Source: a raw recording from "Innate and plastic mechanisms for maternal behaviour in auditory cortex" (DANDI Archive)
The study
Pups away from the nest emit ultrasonic distress calls, and virgin females can learn to retrieve them while co-housed with a mother and litter. The authors imaged calcium in excitatory or inhibitory neurons of female auditory cortex during pure tones, pup calls and tempo-morphed calls, to ask how much call sensitivity is innate and how experience and oxytocin shape it.

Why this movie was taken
It is one of many recordings of responses to sound, not chosen for what it shows, and may be uneventful. Mouse EV62 (C57BL/6; its description field says NV62), pup experience not described, heard trains of 11 kHz tones at several repetition rates; sound times are not stored, so no change can be tied to a sound. In vivo two-photon imaging of a calcium indicator (not named) in excitatory neurons; a cell brightens as calcium rises with firing. One grey panel, about 0.26 s per frame, 0 to 59.14 s, an excerpt (raw frames 42-275 of 1620). Three-frame running mean (0.8 s) and slight smoothing blur fast events; contrast is fixed, gamma 0.7. No motion or bleaching correction, so the picture may shift. Scale and orientation unknown.

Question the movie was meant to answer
Do excitatory neurons in this field change brightness while tone trains are played, and if so which cells, when and for how long?

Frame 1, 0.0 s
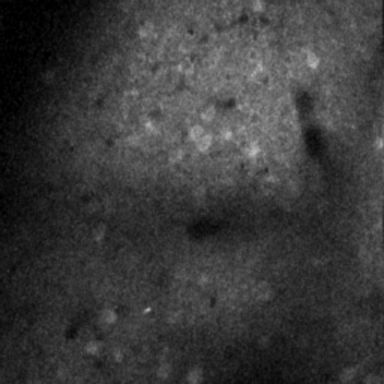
This is the auditory cortex of a living female mouse, where excitatory neurons carry a calcium indicator. When such a neuron fires, voltage-gated channels admit calcium, the indicator brightens within a fraction of a second, and the signal decays as pumps and buffers clear the calcium, usually over about a second or more. Thalamic input and recurrent excitation drive these cells, while local inhibition and synaptic depression limit how well they follow repeated sounds. The 11 kHz trains at different repetition rates probe that following, a property relevant to pup calls, which also come in rhythmic bouts.

At this moment the network shows a resting-like baseline. Labelled axons and dendrites probably make most of the diffuse neuropil glow, and only a few somata stand out: a touching pair, a few brighter neighbours, and scattered dimmer cells across the shaded band. Some somata look like rings with darker centres, as expected if the indicator stays out of the nucleus. Blood vessels, which hold no indicator, probably make the dark elongated gaps and shade the tissue beneath them. One frame cannot tell a firing neuron from one that simply expresses more indicator, so these cells are the reference for later changes.

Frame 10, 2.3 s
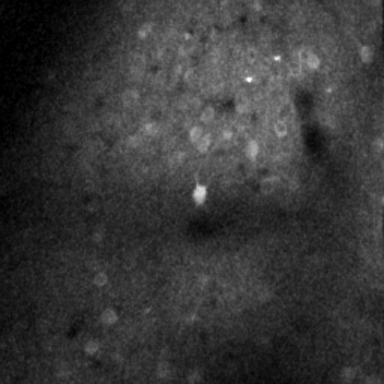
One excitatory neuron beside the dark vessel goes from barely detectable to the brightest soma in the field, most likely through a burst of spikes. Its soma emerges by 0.8 s, peaks near 1.8 s with short dendrites at its upper edge, and is about a fifth dimmer by 2.3 s. Calcium would enter soma and dendrites together, then clear sooner from thin processes because of their high surface-to-volume ratio; in neocortical neurons, spines, with more surface per volume, lose their calcium signal about twice as fast as their parent dendrites (PMC2034355). The oblique processes above the soma behave this way: they rise with it, peak around 1.3–1.5 s and mostly fade by 2.3 s. They are probably its dendrites, although a continuous connection is hard to see.

A shift in tissue depth may contribute, since new ring-shaped somata and bright puncta appear in several places while an earlier punctum fades and one established soma changes outline. Yet this soma brightens roughly tenfold while the field hardly moves sideways and the touching pair stays in place with no clear rise, so refocusing alone is unlikely. The surrounding neuropil dims slightly, so there is no sign of a field-wide response.

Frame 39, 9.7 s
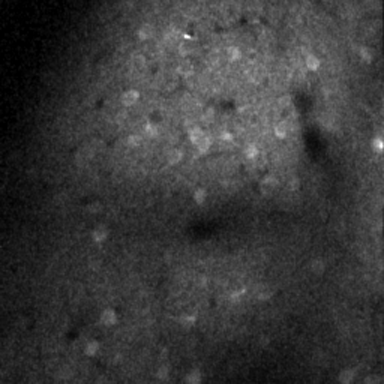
Excitatory neurons brighten one after another rather than together, which fits sparse, asynchronous firing. The cell beside the dark vessel dims steadily from 2.3 s but stays visible in place at 9.7 s, as expected if calcium is clearing after a burst. Its neighbour flares around 3.6 s and is already faint by 4.9 s. An upper soma then brightens at 6.1 s and stays bright through 8.4 s, while the ring-shaped neuron by the other vessel, faintly visible since about 2.5 s, peaks near 7.2 s and another ring-shaped cell appears at 8.4 s. A short process in the deeper-shaded region also stays bright from 6.1 to 8.4 s, perhaps a dendrite.

The longer plateaus probably reflect repeated spiking that renews calcium entry. The touching pair shows no comparable rise, though its outlines soften at 4.9 and 9.7 s, so small movements may contribute to the dimming at 9.7 s.

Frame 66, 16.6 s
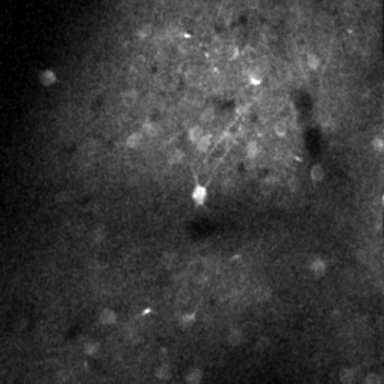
The excitatory neuron beside the dark vessel appears to fire another burst, about as strong as the one near 1.8 s. After a small, brief rise near 11.3 s its soma is dim at 15.4 s and the brightest in the field by 16.6 s, when two long oblique dendrites light up with it. Action potentials that spread back from the soma and open dendritic calcium channels probably explain this. The dendrites follow the path of the earlier oblique processes, which supports the view that those belonged to this cell. Neighbouring somata mostly keep their places and shapes, which favours firing over a depth shift.

An upper neuron, inconspicuous until 13.3 s, lights up at 14.3 s with an oblique process. The process has faded by 15.4 s while the soma stays bright through 16.6 s, as expected if thin branches clear calcium sooner. Other fine processes in the upper field brighten briefly at 14.3 s too, so shared input or slight movement may contribute. A compact spot at the edge of the touching pair also appears for the first time, grows from about 13.6 s, peaks near 15.1 s and is nearly gone by 16.6 s; it may be a short stretch of dendrite.

A lower neuron rises from about 11 s, peaks near 14.6 s and declines slowly, while an outlying soma is clearly bright only at 16.6 s. Activity stays sparse and staggered, with no link to a tone testable.

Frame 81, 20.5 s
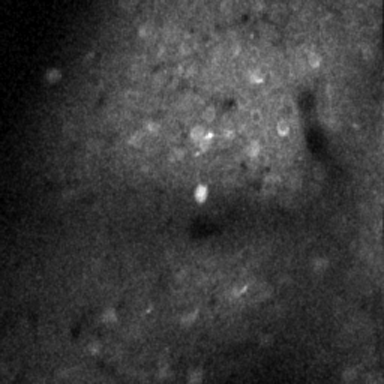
The excitatory neuron beside the dark vessel is probably clearing calcium from its burst, branches first. Its long dendrites are nearly gone by 17.4 s and only short stumps remain through 18.4 s, while the soma stays bright and is only modestly dimmer at 20.5 s. A slow soma like this could also reflect some continued spiking.

Other cells take over in turn. The upper neuron brightens again at 17.9–18.4 s together with an oblique process, as at 14.3 s, then fades, which suggests a second burst. The ring-shaped neuron by the other vessel jumps at 19.2 s and declines by 20.5 s, its centre still dark as expected for a nucleus without indicator. The compact spot at the edge of the touching pair returns from 17.9 s, brighter than at 15.1 s, and peaks around 19.0–20.0 s; it may be a dendrite, and the lower soma of the pair brightens only slightly with it. A deeper process also appears at 19.2 s.

The field shifts slightly by 20.5 s and a ring-shaped soma below the vessel fades, so movement may explain some of the dimming.

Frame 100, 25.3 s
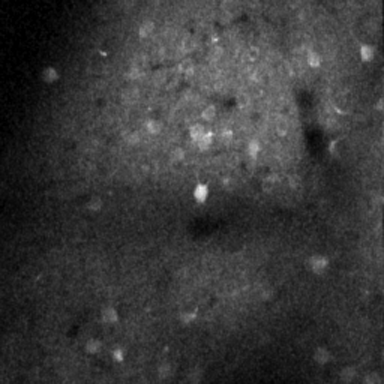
The excitatory neuron beside the dark vessel probably fires again before its calcium has cleared. Its soma dims slightly to 22.0 s, brightens sharply at 23.0 s with a thin upper dendrite, and is still bright at 25.3 s with short stumps. Two other somata, one in the shaded band and one in the lower field, emerge at the same 23.0 s. The first fades by 25.3 s while the second persists. This is the closest grouping so far, so shared input is possible, though without sound times it cannot be called a tone response.

Dendrite-like processes light up on both sides of the other vessel by 22.0 s, and a branched one follows at 23.8 s. Their parent cells are not evident, so local or back-propagated calcium entry and a small focal shift both remain possible. The ring-shaped neuron nearby decays to near baseline, as expected if its firing has stopped. By 24.6 s, a far upper soma and a small lower soma have joined in, so active cells keep changing.

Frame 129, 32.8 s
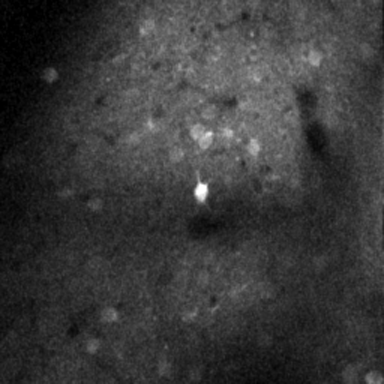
The excitatory neuron beside the dark vessel gradually rebuilds its calcium after several seconds of net clearance. Its soma dims until about 29.7 s, then climbs over roughly 2–3 s and is the brightest in the field at 32.8 s, with the thin upper dendrite visible again from 31.5 s. This climb is slower than the sub-second rises near 1 and 16 s, so it probably reflects spikes added over seconds rather than one compact burst. Together with the earlier rises, it makes this the most consistently active cell.

The compact spot on the touching pair brightens again, strongest at about 26.6–30.2 s, and weakens by 32.8 s. Such repetition suggests a recurrently active dendrite or small overlapping process. The ring-shaped neuron by the other vessel flares near 28 s and fades within about 2–3 s, a briefer event than the spot's. The upper neuron brightens weakly around 28.5–29.5 s, beside a sharper punctum. A lower process lights up with them, and a soma in the shaded band follows at 30.2 s.

Several somata active at 23–25 s, including the far upper one, fade as their calcium probably clears. By 32.8 s the ring-shaped neuron's outline is lost, so a small focal shift may add to the fading.

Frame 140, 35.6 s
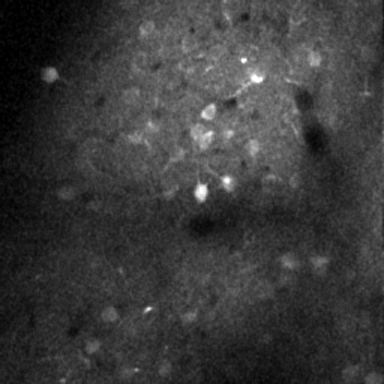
Excitatory neurons and dendrites now become active over a wider area than in the 23 s grouping, suggesting a brief rise in shared drive. First, the cell beside the dark vessel refills its oblique dendrites at 33.3 s. They largely clear by 34.3 s, while its soma dims only by 35.6 s. A ring-shaped neuron just above the touching pair climbs from faint at 33.3 s to a peak near 34.3 s, then declines. Its dark centre fits calcium rising in cytoplasm around an indicator-free nucleus.

From 34.6 s recruitment spreads. The vessel cell's neighbour brightens with a branched dendrite, and an upper punctum and a nearby body follow, the latter with an oblique process by 35.6 s. Two lower somata and scattered fine processes also appear by 35.6 s.

Thalamic or recurrent input could drive this, as could a change in arousal. Most established somata hold their positions, but a small focal shift could still reveal some of the fine processes. Without sound times, a tone response cannot be claimed.

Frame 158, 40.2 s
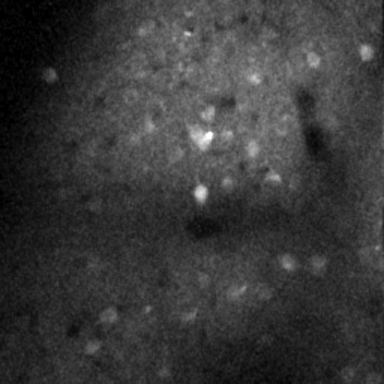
Several excitatory neurons and dendrites become active together near 37.9 s, after the previous wave subsides: the vessel cell's neighbour and the upper body with its oblique process dim, and the vessel cell itself dips by 37.1 s. The vessel cell then refills its soma and oblique dendrites. A crescent-shaped soma to its side brightens with a long, straight process that reaches it, probably its dendrite invaded by back-propagating spikes. That process is fainter at 38.7 s and gone by 39.4 s, while the soma fades more slowly, again as expected if thin branches clear calcium first.

The compact spot on the touching pair also flares, joined to a curved process that extends toward another soma. This strengthens the idea of a recurrently active dendrite, though which cell owns it is unclear. The spot remains bright at 40.2 s, long after the process has faded.

Shared input could explain the grouping, but a tone response cannot be tested. A far upper soma joins from 38.7 s and stays bright, while softer outlines at 40.2 s suggest that slight movement adds to the fading.

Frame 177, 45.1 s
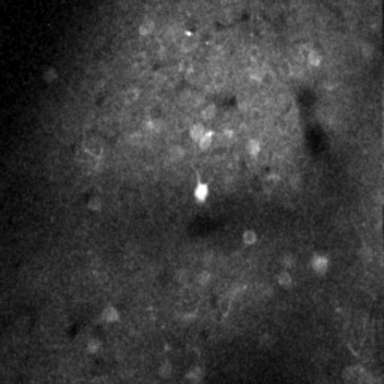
The excitatory neuron beside the dark vessel probably fires another burst on top of incomplete calcium clearance. After a small rebound at 41.0 s its soma dims by more than a third until about 43.0 s. Soma and thin upper dendrite then rise together from 43.5 s, with a second process showing briefly, and the soma is very bright from 44.0 s through 45.1 s. The joint rise fits spikes that invade the proximal dendrite, although frame averaging would hide any short lead of one over the other.

Across the vessel, a ring-shaped neuron appears at 41.0 s, strengthens by 41.7 s with a faint process, holds through 43.5 s and then dims. Its plateau fits sustained firing, but outlines sharpen across the field at 41.0 s, so its appearance may partly be refocusing. A lower soma flares only at 41.0–41.7 s. Of two neighbouring somata, one brightens at 43.5 s as the other fades, which argues against shared drive to the two.

The far upper soma and the spot on the touching pair decline, while separate branched processes appear at 45.1 s without obvious parent somata.

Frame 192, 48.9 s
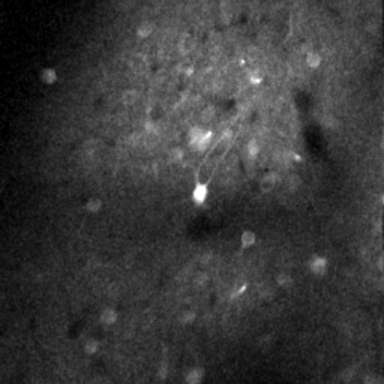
The excitatory neuron beside the dark vessel probably fires another burst after about two seconds of net calcium clearance. Its soma dims until about 47.4 s and recovers sharply by 48.1 s. Its two long oblique dendrites fill in step with the soma, are strongest near 48.4 s and are already weakening at 48.9 s while the soma stays very bright. Spikes that back-propagate from the soma would load both together, and earlier loss from the thin branches fits their faster clearance. A slight field shift near 48.9 s may alter how sharply the branches appear.

The spot on the touching pair flares earlier, from 46.3 s to about 47.6 s, with a short link toward a neighbouring body, again like a recurrently active dendrite. The upper soma of the pair also brightens briefly near 46.9 s, its clearest rise so far. The outlying soma that first lit up at 16.6 s brightens by 47.1 s and stays bright, while an upper punctum and a lower process peak near 47.6–48.1 s. A process near the other vessel flashes at 48.1 s. These staggered onsets again suggest sparse activity rather than one field-wide response.

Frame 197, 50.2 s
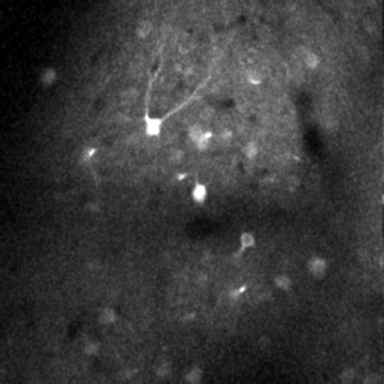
A previously faint excitatory neuron beside the touching pair probably fires a strong burst, the clearest new recruitment so far. Its soma and two diverging dendrites are barely visible at 49.2 s, rise together at 49.4 s and are very bright by 49.9 s. The joint filling fits spikes back-propagating from the soma, and frame averaging probably stretches what was a faster rise. By 50.2 s the far ends of the dendrites are dimming while the soma and proximal branches stay bright, so clearance seems to start in the thinner parts.

The vessel cell moves the other way: its long dendrites empty by about 49.7 s, leaving stumps on a still-bright soma. From 49.4 s an outlying body with a thin curved process and a compact spot near the vessel cell also light up, and a lower soma strengthens. This clustering allows shared input, but slight focal drift may contribute, since a ring outline just below the crescent soma, visible at 48.9 s, is lost by 49.9 s. A tone response remains untestable.

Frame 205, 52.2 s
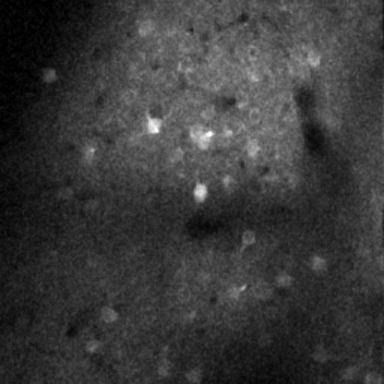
The group of excitatory neurons recruited near 49.4 s is now mostly clearing calcium, with little sign of renewed firing. The strongly bursting neuron beside the touching pair loses its two dendrites from the far ends inward: they shorten at 50.4 s and are down to stumps by about 51.2 s. Its soma stays very bright until then and is clearly dimmer by 52.2 s. Thin branches have more membrane per volume, so pumps there can probably remove calcium faster. The spot near the vessel cell fades within about a second, while the vessel cell and the lower ring-shaped soma with its process dim more gradually. This shared decline fits a brief common drive ending, although it does not prove one.

Activity does not stop entirely. A ring-shaped neuron between the pair and the other vessel emerges at 50.9 s, is clearest near 51.2–51.5 s and fades by 52.2 s. Brief firing or slight refocusing could explain it, as fine cell outlines also change nearby. The vessel cell's neighbour, quiet since its activity near 35 s had faded, begins to brighten at 52.2 s just as the others decline, which suggests a separate drive.

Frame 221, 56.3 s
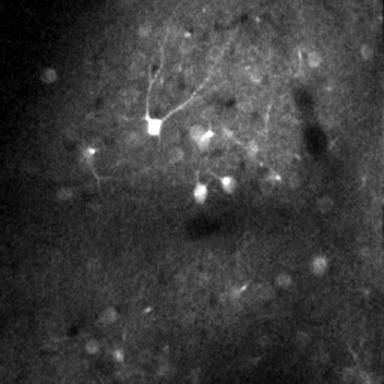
Two excitatory neurons that burst near 49.4 s are recruited together again, which makes shared input to them more plausible. The strongly bursting neuron beside the touching pair clears calcium until 55.6 s. By 56.3 s its soma is the brightest in the field, with two long upper dendrites and short lower processes filled, as expected if spikes back-propagate through the tree. The outlying body with the curved process lights up with it, as before. The vessel cell, which had also been dimming, rebounds with its upper dendrite, and a lower soma and scattered processes join in. The group only partly repeats: the compact spot near the vessel cell that lit up at 49.4 s stays dark, while the crescent soma with its straight process, quiet then, now brightens.

The vessel cell's neighbour follows its own timing. It brightens with a curved dendrite at 53.0 s, fades partly by 54.3 s, and flares more strongly at 55.0–55.6 s while the vessel cell stays dim, so the two are not simply driven together. The spot on the touching pair also strengthens at 55.0–55.6 s. The lower ring-shaped soma nearly vanishes by 56.3 s, so slight refocusing may reveal some fine processes.

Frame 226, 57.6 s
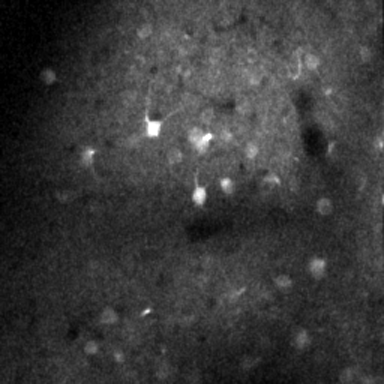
The excitatory neurons recruited near 56.3 s are probably clearing calcium, again starting with their thin branches. The strongly bursting neuron beside the touching pair keeps its long dendrites filled through 56.6 s. They then shorten from their far ends and are faint proximal stretches by 57.6 s, while its soma stays very bright. The outlying body and its curved process fade too. Of the two somata beside the dark vessel, one stays bright with a short upper dendrite as the other dims and loses its oblique branch. Several processes peak near 56.6 s and are mostly gone by 57.1–57.3 s. The repeated rise and shared decline fit a second brief common drive.

Clearance is not the whole explanation: ring-shaped cell outlines in the upper field also blur from 57.1 s, so a small focal shift probably hastens the apparent loss of fine branches. Meanwhile the spot on the touching pair stays bright, and a hooked process by the other vessel and a compact lower process become clearer, through local activity or refocusing.

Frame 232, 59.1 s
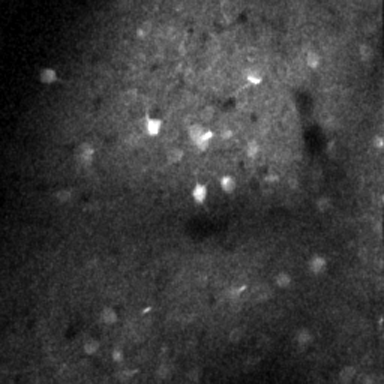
The upper neuron that fired near 14.3, 18.4 and 35.6 s probably fires again just as the 56.3 s group goes quiet. Its compact body is faint at 57.9 s, brightens at 58.1 s with the same oblique process toward a small dark gap, and is brightest around 58.6–59.1 s. By 59.1 s the process is weakening while the body stays bright, again as expected if thin branches clear calcium first. The body is flattened, so only the edge of a soma or a thick dendrite may be in focus.

The strongly bursting neuron is down to short stumps on a still-bright soma, and the outlying body dims. The vessel cell dims to about 58.1 s and then partly recovers by 58.9 s, although its upper dendrite shrinks, so some spiking probably continues. The outlying upper soma brightens to nearly twice its earlier level. The hooked process disappears by 58.4 s and ring-shaped outlines soften as the field shifts, so part of these losses is probably refocusing.

Across the minute, individual cells change clearly, mostly for seconds and at staggered times, with a few brief groupings; whether tones drive them remains untestable.

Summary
Excitatory neurons of auditory cortex admit calcium when they spike, so their indicator reports firing, smeared over seconds by slow clearance. At 0 s few somata stood out from the neuropil. The cell beside the dark vessel rose by 1.8 s and brightened repeatedly afterwards (about 16.6, 23.0, 32.8, 37.9, 44.3, 48.1 and 56.3 s), often with its oblique dendrites, which rose together with the soma. An upper neuron with an oblique process recurred too (about 14.8, 18.7, 35.6, 49.4 and 58.9 s). Other somata brightened at staggered times. Looser groupings appeared near 23, 35 and 38 s. The clearest came at 49.4 s, when a faint neuron beside the touching pair filled its soma and two dendrites together with an outlying body; both did so again at 56.3 s, though other partners differed. Dendrites usually dimmed before somata, probably because thin branches clear calcium faster, although small focal shifts also removed fine processes.

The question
Individual excitatory neurons do change brightness, but the movie answers the question only partly. It shows which cells and when: the vessel cell rises repeatedly from 0.8 s and usually declines over several seconds; the strong burster rises at 49.4 and 56.3 s, with dendrites lit for roughly one second and the soma still bright at 59.1 s; the ring-shaped neuron by the other vessel stays raised from about 2.5 to 10 s, peaking near 7.2 s, then has events of about 3 s near 19.7 and 28 s. Compare 0.0 s with 20.5 and 50.2 s. No strong response sweeps the field; the diffuse neuropil only drifts up and down together by about 5–7%, which could be weak shared activity or movement. Whether tones or repetition rate drive any event cannot be answered without sound times. Uncorrected movement and averaging blur the durations, and the brightest somata reach the display ceiling, so their peaks cannot be ranked.

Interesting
1. The strong burster and the outlying body rise together twice, about seven seconds apart, while the vessel cell's neighbour keeps other timing. They may share input, but a fixed ensemble looks doubtful: in another recording of this field during 22 kHz trains the burster fires twice while the outlying body stays dark, unless that body lay out of focus. Confidence is low. Motion-corrected correlations over all 1620 frames, aligned to sounds and arousal, would test it.

2. The compact spot on the touching pair is absent at 0 s, first flares near 15 s, recurs from 17.9 s and is bright at 59.1 s. The lower soma of the pair brightens weakly in step with it and the upper soma hardly at all, so it is probably a dendrite of the lower cell or a process lying across it. Confidence is moderate that it is recurrently active, low to moderate on origin. A z-stack and sparse labelling could trace it.

3. The vessel cell and burster sometimes fill long dendrites and at other times only stumps. Burst strength could decide how far calcium signals spread, but focus could too. Confidence is low; fast volumetric imaging with targeted electrical recording would separate these.

